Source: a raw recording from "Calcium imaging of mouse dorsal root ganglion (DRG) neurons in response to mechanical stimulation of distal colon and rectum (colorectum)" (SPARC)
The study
Colorectum, spinal nerves and DRGs (T12 to S1) are kept alive together ex vivo in Krebs solution at 32–34°C. The colorectum is stimulated mechanically (distension, mucosal shear) and then chemically, to characterise its sensory neurons and map where they lie.

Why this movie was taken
It is one of many recordings, not chosen for what it shows, and may be uneventful. T12 ganglion, mouse 20200924, saline group; the file name indicates graded distension (steps from 15 to 60 mmHg). VGLUT2 sensory neurons express GCaMP6f (brighter when calcium rises); widefield. Left: fluorescence as deposited, reduced in size. Right: same field, aligned, showing each spot's rise over baseline relative to its surroundings (black none, white 5%), lightly smoothed in space and time; it hides changes shared by the whole field, and movement, focus shifts or debris can light it up. Rings or crescents during shifts are probably dust. One contrast throughout. 175 frames, one kept in 7 of 1225, so brief events can be missed. No time stamps (complete recordings last about 30–35 s); stimulus onsets and scale not recorded. Only a small share of a ganglion's neurons serve the colon.

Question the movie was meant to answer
Do any neurons in this ganglion change calcium during colorectal distension, and if so, which and when?

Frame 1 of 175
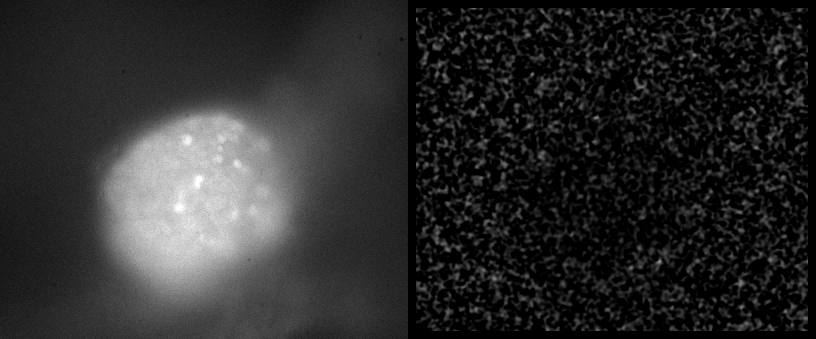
The T12 ganglion holds the cell bodies of spinal sensory neurons, each with one branch running to the periphery and one to the spinal cord. A few should end in the colorectal wall, where stretch opens mechanically gated channels in their endings. If the depolarisation is large enough, action potentials travel up the nerve and invade the soma, where voltage-gated calcium channels open and GCaMP6f reports the entry as a fast rise and a slower decay. Graded distension therefore tests which somata receive spikes from the gut, and roughly at what load: in other studies, some colonic afferents fire at low pressure and others only near noxious pressure.

At the start the ganglion appears quiet. Its rounded body glows diffusely, as expected from many VGLUT2 neurons with resting GCaMP6f blurred together in widefield, and a faint band, probably nerve or root, leaves one side. About ten somata or parts of somata stand out, but steady brightness could mean high GCaMP expression, raised resting calcium, a shallow position or autofluorescence, so it does not identify colonic afferents. The rise-over-baseline map shows only fine speckle, weaker inside the ganglion than outside it, so no neuron shows a calcium rise distinguishable from noise yet.

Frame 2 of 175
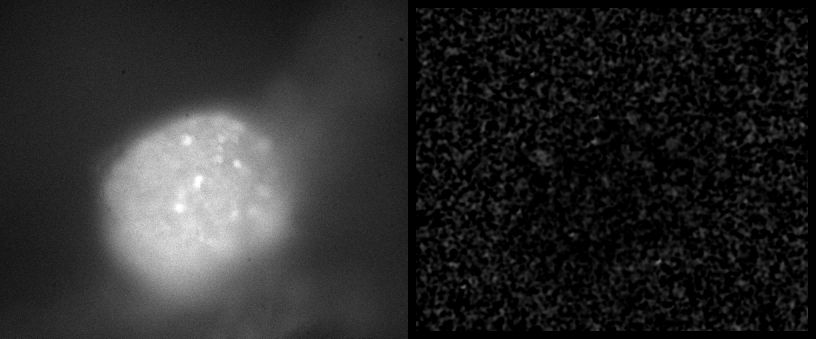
One patch of the ganglion sits slightly above its baseline, but it is not clearly a neuron gaining calcium. Near the upper margin, on the side away from the nerve-like band, a faint, compact excess stands slightly above the speckle. Averaged over a soma-sized area it is no stronger than in the first frame, where coarser speckle hid its breadth, so no onset has been seen. It is broad enough to be a soma blurred by overlying tissue, and no distinct cell stands out there in the raw fluorescence. A few action potentials just before the recording began could leave such a remnant, but a slight focus difference or slow local dimming would look the same, so it needs to rise and decay like a calcium transient before it counts.

The conspicuous somata keep their brightness. A tiny speck at the edge of one of them is too small and sharp to be a whole-cell rise and is more likely slight movement. No neuron can yet be called distension-responsive.

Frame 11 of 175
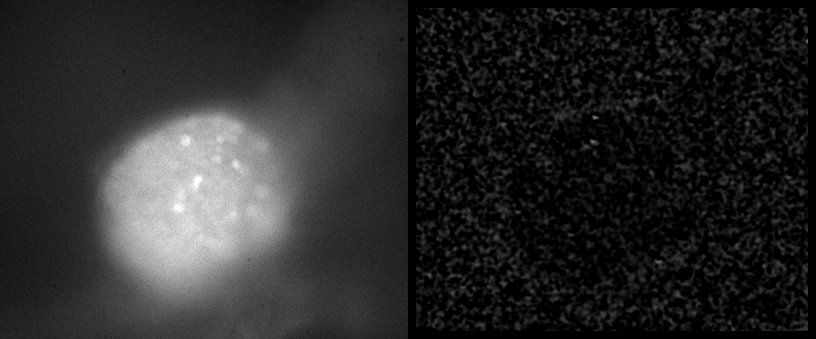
The patch near the upper margin is fading slowly rather than clearing like a calcium transient. It has been weakening since the first frame and by frame 11 keeps a little under half its starting strength, so after nearly 2 s, if the recording lasts the usual 30–35 s, it has not reached the background. A soma emptying the calcium of a few spikes through pumps and exchangers should fall faster with GCaMP6f. Slow dimming fits better, because the whole ganglion is also losing a little fluorescence, though slight refocusing could contribute.

Beside the nerve-like band, an equally faint, soma-sized patch appears at frame 11. It barely exceeds the speckle and was absent at frame 9, so it is only a candidate for a deep neuron receiving a spike or two.

The whole ganglion has shifted very slightly while the debris stayed put. Small sharp spots have strengthened at the edge of one bright soma and at a dark particle on the margin, where movement would produce them without calcium entry. Whether distension has begun is unknown, so this quiet does not show that these neurons are insensitive to stretch.

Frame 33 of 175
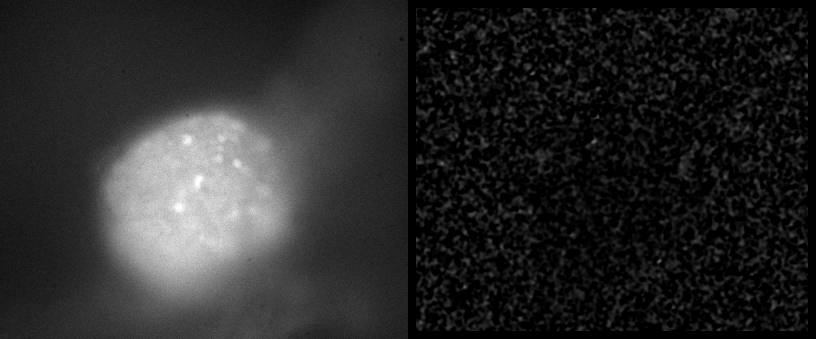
A soma beside the nerve-like band is probably receiving occasional spikes. The faint patch that appeared there at frame 11 was gone by 13, returned at 22–24, and rose again at 31–32, weakening by 33. Each rise is brief, roughly half a second if the recording has the usual length, and centred on almost the same spot; noise rarely returns to one place. In a companion distension recording of this ganglion, an unmistakable neuron flashes at this very position. Here its rises barely exceed the speckle and look broader than a sharp cell body, as expected if the soma lies deep or out of focus and each event is only a few spikes. The events recur irregularly, so they need not follow a stimulus.

The patch inside the upper margin is still faintly visible, but it wavers without a sharp rise and fall, so slow dimming or slight refocusing explains it better.

The conspicuous somata hold their brightness, which argues against sustained strong firing in them. The small sharp spots at a soma edge and at the margin persist without swelling or decaying like transients, which still fits slight movement. No neuron can yet be linked to distension.

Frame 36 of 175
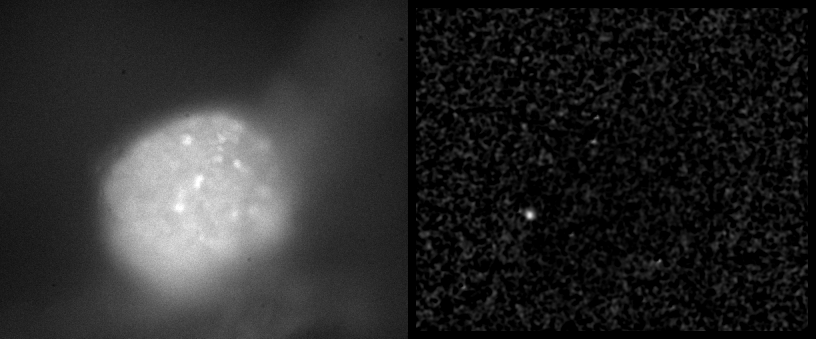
A second neuron now gives the first strong calcium rise of the recording. It lies just inside the ganglion's edge, on the flank opposite the nerve-like band. Its signal was hardly distinguishable at frame 33, faintly present at 34, then climbed through 35 and 36 to near the top of the 5% scale, about half a second if the recording has the usual length. A compact, soma-sized rise that strengthens in one place fits a train of action potentials invading the cell body, with calcium entering through voltage-gated channels faster than it is cleared. The cell does not stand out in the raw fluorescence, so out-of-focus glow from its neighbours probably dilutes a larger change.

Movement is unlikely, because the small edge spots barely changed meanwhile. The faint rise beside the band was already fading by frame 34, as a small transient would, so the two cells were not driven in step. Such sparse activity is expected if few somata serve the colon, but without a stimulus time the flank neuron's firing could be distension-evoked or spontaneous.

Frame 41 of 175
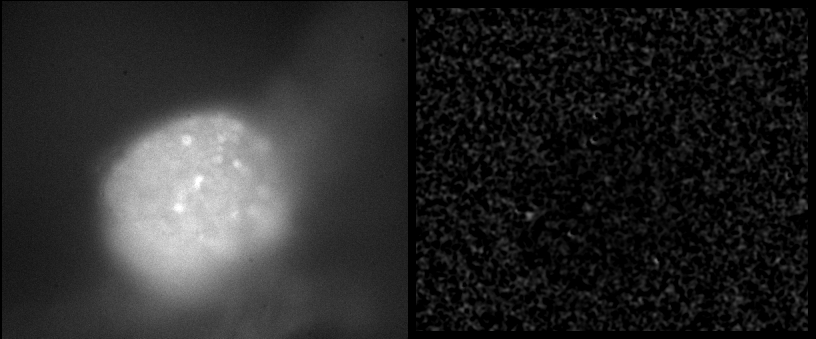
The flank neuron's first calcium transient is brief but has not quite cleared. Its signal held near its peak through frame 37, dropped clearly at 38, and by 40 was down to roughly a quarter of its peak, a fall of about half a second if the recording has the usual length. Rise and decay in one soma-sized spot strengthen the case for spikes invading a cell body. The quick fall suggests that firing stopped and that pumps, exchangers and buffers were clearing the calcium, so a short burst, or even very few spikes, now fits better than the longer train my last note implied. A neuron firing throughout a sustained stretch would probably have stayed elevated, but a rapidly adapting afferent or a spontaneous discharge would both look like this.

The faint return at frame 41 is not yet a second response. Dust shifted relative to the ganglion at frame 40, and thin crescents appeared, one beside this soma, so tissue movement could explain it. What moved the tissue is unknown. The neuron beside the band shows nothing above the speckle.

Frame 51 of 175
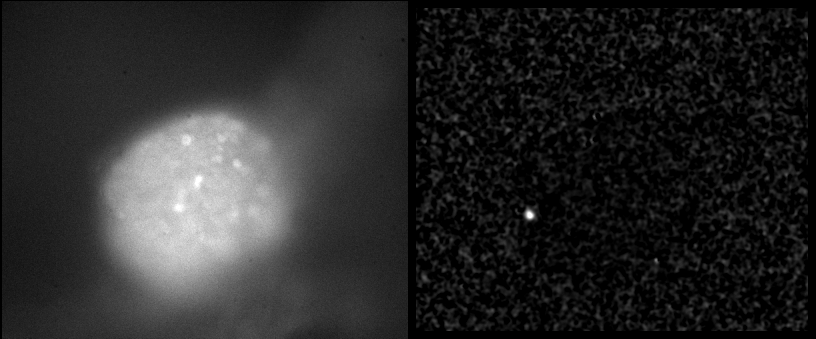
The flank neuron is firing again, and harder than before. The faint return at frame 41 now looks like the start of this second response rather than movement: the same soma-sized spot was bright by 43, sagged slightly around 45–46, climbed to its strongest at 48–49, and has eased only slightly by 51, while the crescent-shaped movement signals stayed weak. Calcium has therefore stayed up for nearly 2 s if the recording has the usual length, longer than the first transient. The dip and second climb suggest a further burst adding calcium before pumps and exchangers had cleared the last. The map reaches its 5% limit, but the raw fluorescence rises about 10% over its surroundings, against 5–6% in the first response, and the soma is now just discernible there.

A weak burst followed by stronger firing is what a stretch-sensitive afferent might do as distending pressure rises, but irregular spontaneous bursting would look similar without a stimulus time.

The neuron beside the nerve-like band also gave a small transient, its clearest so far, rising at frame 44, strongest at 45 and gone by 48. It was over before the flank neuron's peak, so the two cells were not firing together throughout.

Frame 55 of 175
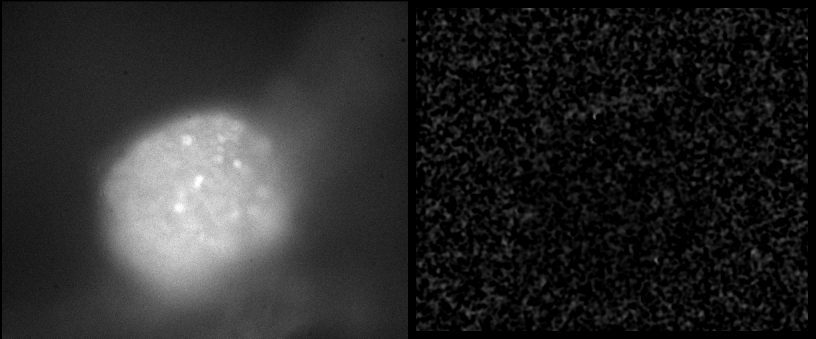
The flank neuron has ended its second burst and nearly cleared the calcium. Its signal was still high at frame 51, dropped clearly at 52, was about a third of its peak at 53 and only a faint remnant by 54–55, a fall of about 0.6–0.8 s if the recording has the usual length. Such a steep, uninterrupted fall suggests that spiking stopped fairly abruptly, leaving pumps, exchangers and buffers to restore resting calcium. The near-complete recovery, despite the stronger second response, argues against lasting calcium overload in a damaged cell.

Firing may have stopped because a stretch was released or the ending adapted, or because a spontaneous burst ended; without a stimulus time these look alike. A faint, diffuse band now follows the ganglion's upper margin, more like slight movement or refocusing than somata firing. It appeared after the neuron's decline began, so it probably does not explain that fall. The neuron beside the nerve-like band shows no new rise.

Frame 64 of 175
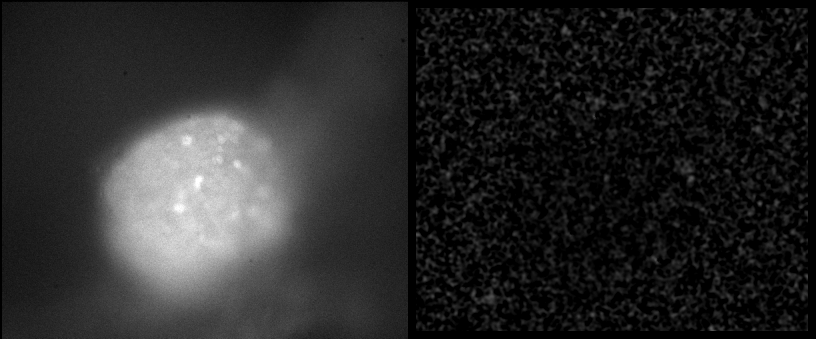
The flank neuron stays silent after its second burst, while the neuron beside the nerve-like band becomes active again. At the flank soma, only a weak tail is left after frame 55 and nothing new rises by 64, nearly 2 s if the recording has the usual length. The earlier gap between its two responses was much shorter, so this pause suggests that whatever drove the firing has stopped or the ending has adapted. A spontaneously bursting cell could pause this long too.

At frame 64 a faint, soma-sized patch appears beside the band, hardly present at 63. It is where small rises came at frames 11, 22–24, 31–32 and 44–46, so a few spikes invading that deeper soma now explain it better than noise. It fires with the flank neuron silent, so the two need not share a drive.

One conspicuous soma near the upper margin showed a thin ring at its edge from about frame 57 to 61, gone by 63. Calcium entry should brighten the whole cell body, so a rim with a dark centre fits slight refocusing or movement better. The diffuse band along that margin also failed to develop into distinct somata.

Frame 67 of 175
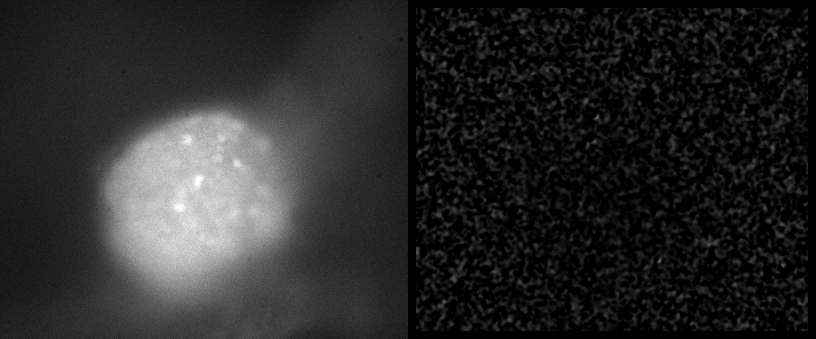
The neuron beside the nerve-like band has given another small, brief transient. Its soma-sized patch held at frame 65, fell sharply at 66 and was close to the speckle by 67, so it lasted half a second or so if the recording has the usual length. That is what very few spikes should give in a deeper soma: a small rise, quickly cleared. Its recurrence in one place makes it probably real, although one such event alone could not be told from noise or slight refocusing. It stays far weaker than the flank neuron's bursts.

The flank neuron stays at rest, extending its silence after the second burst. Small sharp spots return at the edge of the conspicuous soma near the upper margin and at the dark particle above it, while the dust shifts slightly. These fit renewed slight movement of the tissue rather than calcium entry. The ganglion therefore has one strong responder and one probable, weakly flickering neuron, neither with a demonstrated link to distension.

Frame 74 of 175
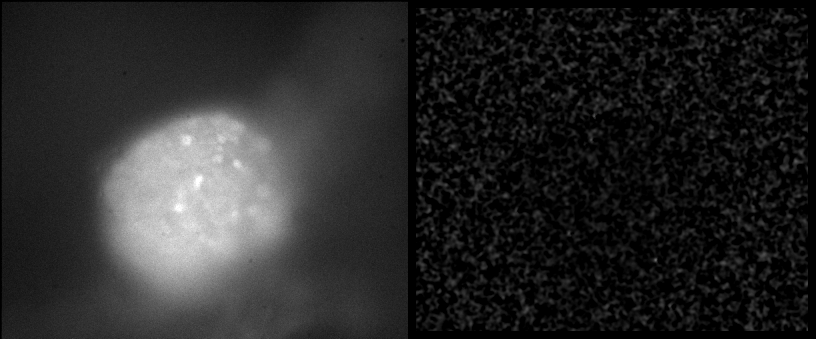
The ganglion stays at rest: no soma shows a calcium rise above the speckle, so if any neuron fired here, it did so too little, too deep or too briefly to register. The flank neuron has now been silent since about frame 55, some 3.5 s if the recording has the usual length, well beyond the pause between its two bursts. With its calcium cleared, this silence probably reflects a lack of spikes reaching the soma. A released or steady stretch to which the ending has adapted would explain that, but so would a long gap in spontaneous bursting.

The neuron beside the nerve-like band is quiet too, but its earlier rises came at irregular intervals of a few seconds or less, so a gap this short says little about it. The small edge spots at the conspicuous upper soma and the dark particle have faded without any whole-cell rise, as slight movement would predict. The conspicuous somata also keep their brightness.

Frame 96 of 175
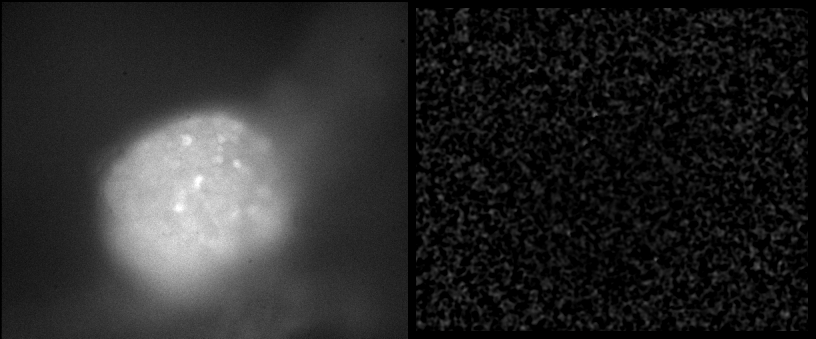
The ganglion remains at rest, with no soma showing a calcium rise that stands clear of the speckle. The flank neuron's silence now extends to roughly 7–8 s since frame 55, if the recording has the usual length, far longer than both of its responses and the pause between them. Its activity so far is therefore one short cluster of two bursts, not regular repetitive firing. That would fit a discrete stimulus that ended or to which the ending adapted, but spontaneous bursts can also cluster, and a very few spikes could go undetected. The neuron beside the nerve-like band is silent as well, for longer than any of its earlier pauses, so its firing is irregular.

If a distension step occurred during this stretch, it recruited no detectable soma; without stimulus times, this cannot be called insensitivity. A faint patch at frame 78 lay outside the ganglion and did not persist, showing that noise alone can produce a single faint patch, though not the repeated rises at one place beside the band. The small edge spots near the upper conspicuous soma return only slightly, still as movement would predict.

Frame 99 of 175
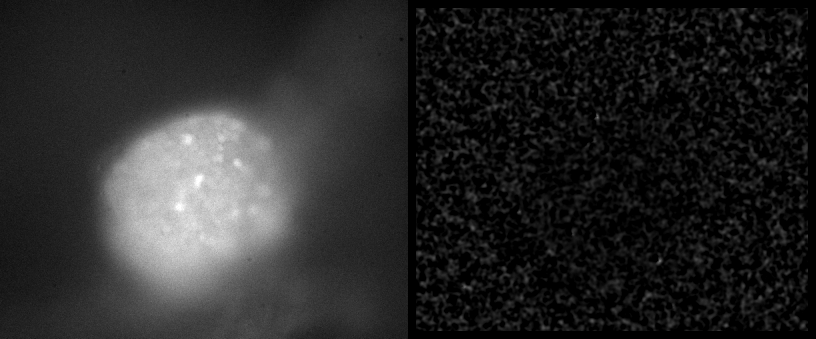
The ganglion does not visibly change over these three frames, roughly half a second if the recording has the usual length. No soma gains calcium above the speckle, and the flank neuron stays at rest. This short interval adds little to the long silence already described, except that no new burst has begun.

The only marks that sharpen by frame 99 are tiny ones. One is at the upper edge, where movement specks appeared before, and the other coincides with a dark particle at the lower margin. Both are much smaller than a cell body, whereas the flank neuron's calcium entry lit a whole soma, so they fit another slight shift of tissue against dust. That shift cannot be taken as a sign of distension, because its cause is unknown.

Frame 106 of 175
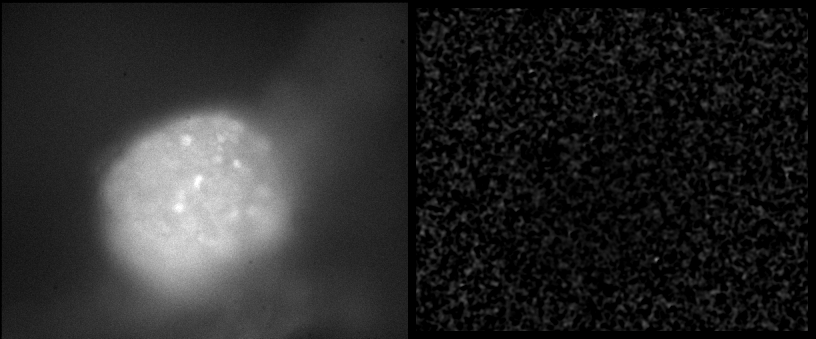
The ganglion remains essentially at rest, with at most one very weak candidate on the flank opposite the nerve-like band. There, a faint patch about as broad as a blurred soma emerges around frame 104, is still there at 105 and has almost merged with the speckle by 106, some 0.4–0.6 s if the recording has the usual length. Very few spikes invading a cell body could give so small a rise. However, it stays far below the flank neuron's two responses and barely exceeds the surrounding noise, so I would not call it renewed firing, nor assign it to that neuron.

The tissue shifts slightly at frames 105–106, and tiny specks sharpen again by the upper conspicuous soma and at the dark particle near the lower margin. The patch began before this shift, but slight refocusing could still explain it. The conspicuous somata show no whole-cell rise, so the shift was not accompanied by detectable recruitment.

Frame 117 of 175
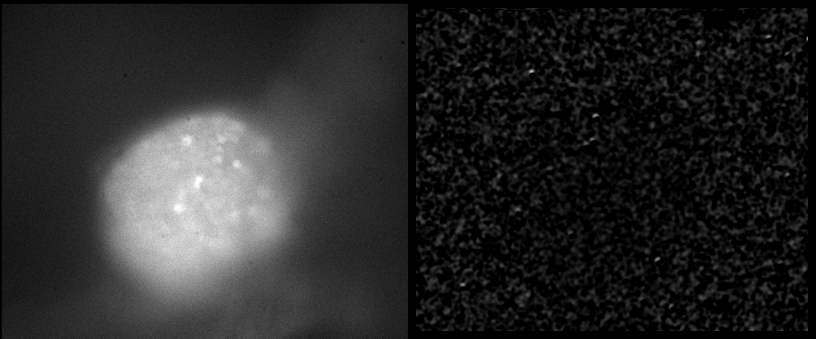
The ganglion stays at rest over about 2 s, if the recording has the usual length: no cell body shows a calcium rise clear of the speckle. The flank neuron's silence since frame 55 now reaches roughly 11–12 s, so its two bursts remain an isolated cluster. Its ending may no longer be stretched, may have adapted or may simply be between spontaneous bursts. The weak patch seen around frame 104 has not grown or returned, so it now looks more like noise or refocusing than firing.

The tissue is probably creeping slightly, because several tiny specks strengthen together by frame 117, some at dust particles well outside the ganglion, where no neuron could produce them. Those at the upper conspicuous soma's edge and on the flank opposite the nerve-like band are equally small, and none fills a cell body. If this drift accompanies distension, it has not recruited any detectable soma.

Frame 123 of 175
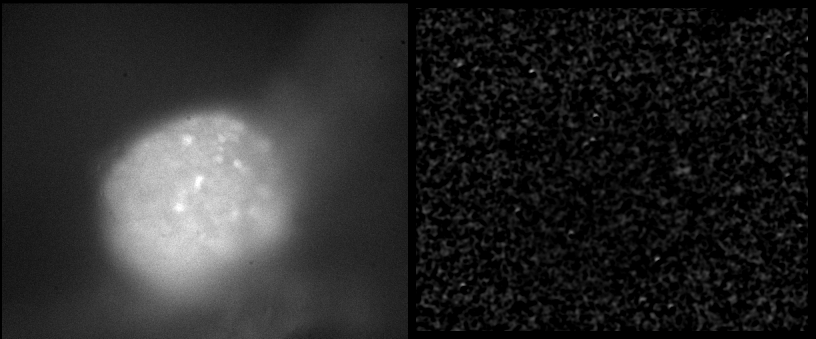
The neuron beside the nerve-like band is probably receiving spikes again after a long silence. A faint patch rises there at frames 118–120, dips at 121 and returns at 123, all within about a second if the recording has the usual length. Its soma-sized spread and its place match the small transients seen earlier, up to frame 65, so two closely spaced groups of a few spikes in a deeper soma are likely. Each rise on its own is no stronger than noise can be, as a similarly faint patch outside the ganglion at frames 122–123 shows; it is the return to one spot that favours a cell. Its long pause and then paired activity suggest irregular firing, whether spontaneous, driven by contraction of the gut or evoked by stretch.

The flank neuron remains silent, now for roughly 12–13 s if the recording has the usual length, so its two bursts have not recurred. The two neurons are therefore not driven together. Tiny specks at the upper conspicuous soma's edge and at dust persist without spreading across a cell body, as slight movement would predict.

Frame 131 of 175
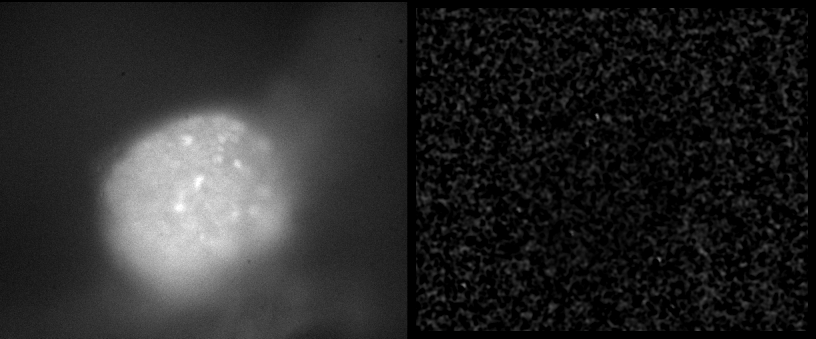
The neuron beside the nerve-like band has finished another small transient. Its patch was still visible at frame 124, weaker at 125, and had merged with the speckle by 126, half a second or so if the recording has the usual length. So quick a clearance fits only a few spikes in a deeper soma. With several similar rises now seen at that one place, a single irregularly firing neuron is more likely than repeated noise, though its weak signal leaves the number of spikes unknown.

The flank neuron stays at rest, now for about 13–15 s since its second burst, so whatever drove that cluster has not detectably driven it again. The specks at the upper conspicuous soma's edge and at dust outside the ganglion fade together by frames 130–131, while one at the upper margin changes shape. Such a joint change as dust and tissue shift slightly fits movement, not calcium clearance, and no cell body is recruited with it.

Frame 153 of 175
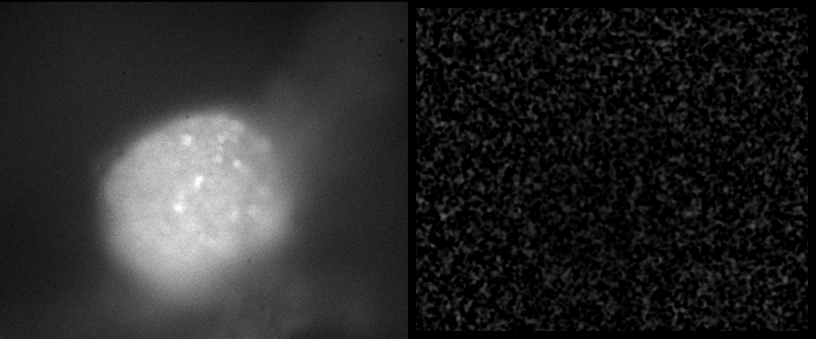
The ganglion stays at rest for about 4 s, if the recording has the usual length, with no soma gaining calcium clear of the speckle. The flank neuron's silence since frame 55 now spans roughly 17–20 s. Near frame 146 a tiny speck appears just inside its flank, but it is smaller than a cell body and gone by 149, so it does not show renewed firing. This neuron probably sends few or no spikes to its soma now, because its ending is unstretched or adapted, or because spontaneous bursts are rare.

The speck at the upper margin strengthens briefly around frame 138, the one at the dark particle persists a little longer, and both have nearly vanished by 153. They never fill a soma, so the tissue has probably settled back against the dust rather than cleared calcium. If distension was applied here, it recruited no detectable neuron.

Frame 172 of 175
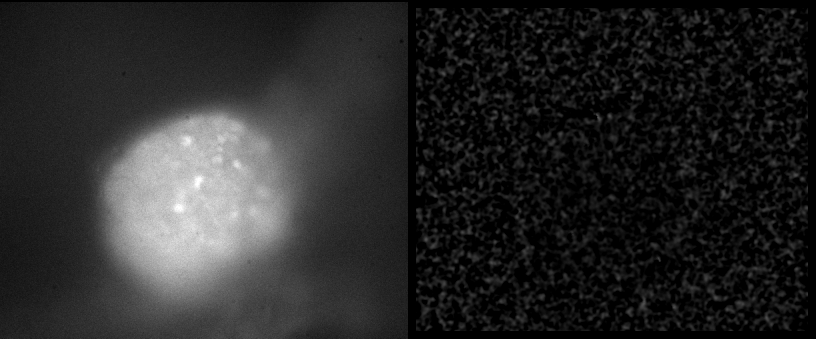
The ganglion nears the end of the recording mostly at rest, with one faint return of activity. At frame 172 a weak, soma-sized patch appears beside the nerve-like band, where small transients came before, so that neuron has probably received a few spikes again after about 8 s of quiet, if the recording has the usual length.

A thin, broken line appears along the upper margin around frames 156 and 163, and a tiny speck is there again at 172. They trace the ganglion's edge rather than fill cell bodies, so slight movement or refocusing explains them better than firing.

The flank neuron has now been silent for some 20–23 s, against only about 4 s of activity from frame 34 to 55. In a related study of lumbosacral ganglia, steps lasted 5 s and low-threshold afferents fired at all pressures (PMC6513768), so an afferent of that kind should have fired again if pressure kept rising here. T12 neurons would instead reach the gut through splanchnic nerves, whose muscular afferents adapt faster to maintained distension than pelvic ones (PMC6288476). Rapid adaptation, an early stimulus or spontaneous bursting all remain possible, and weak or deep responders could have been missed.

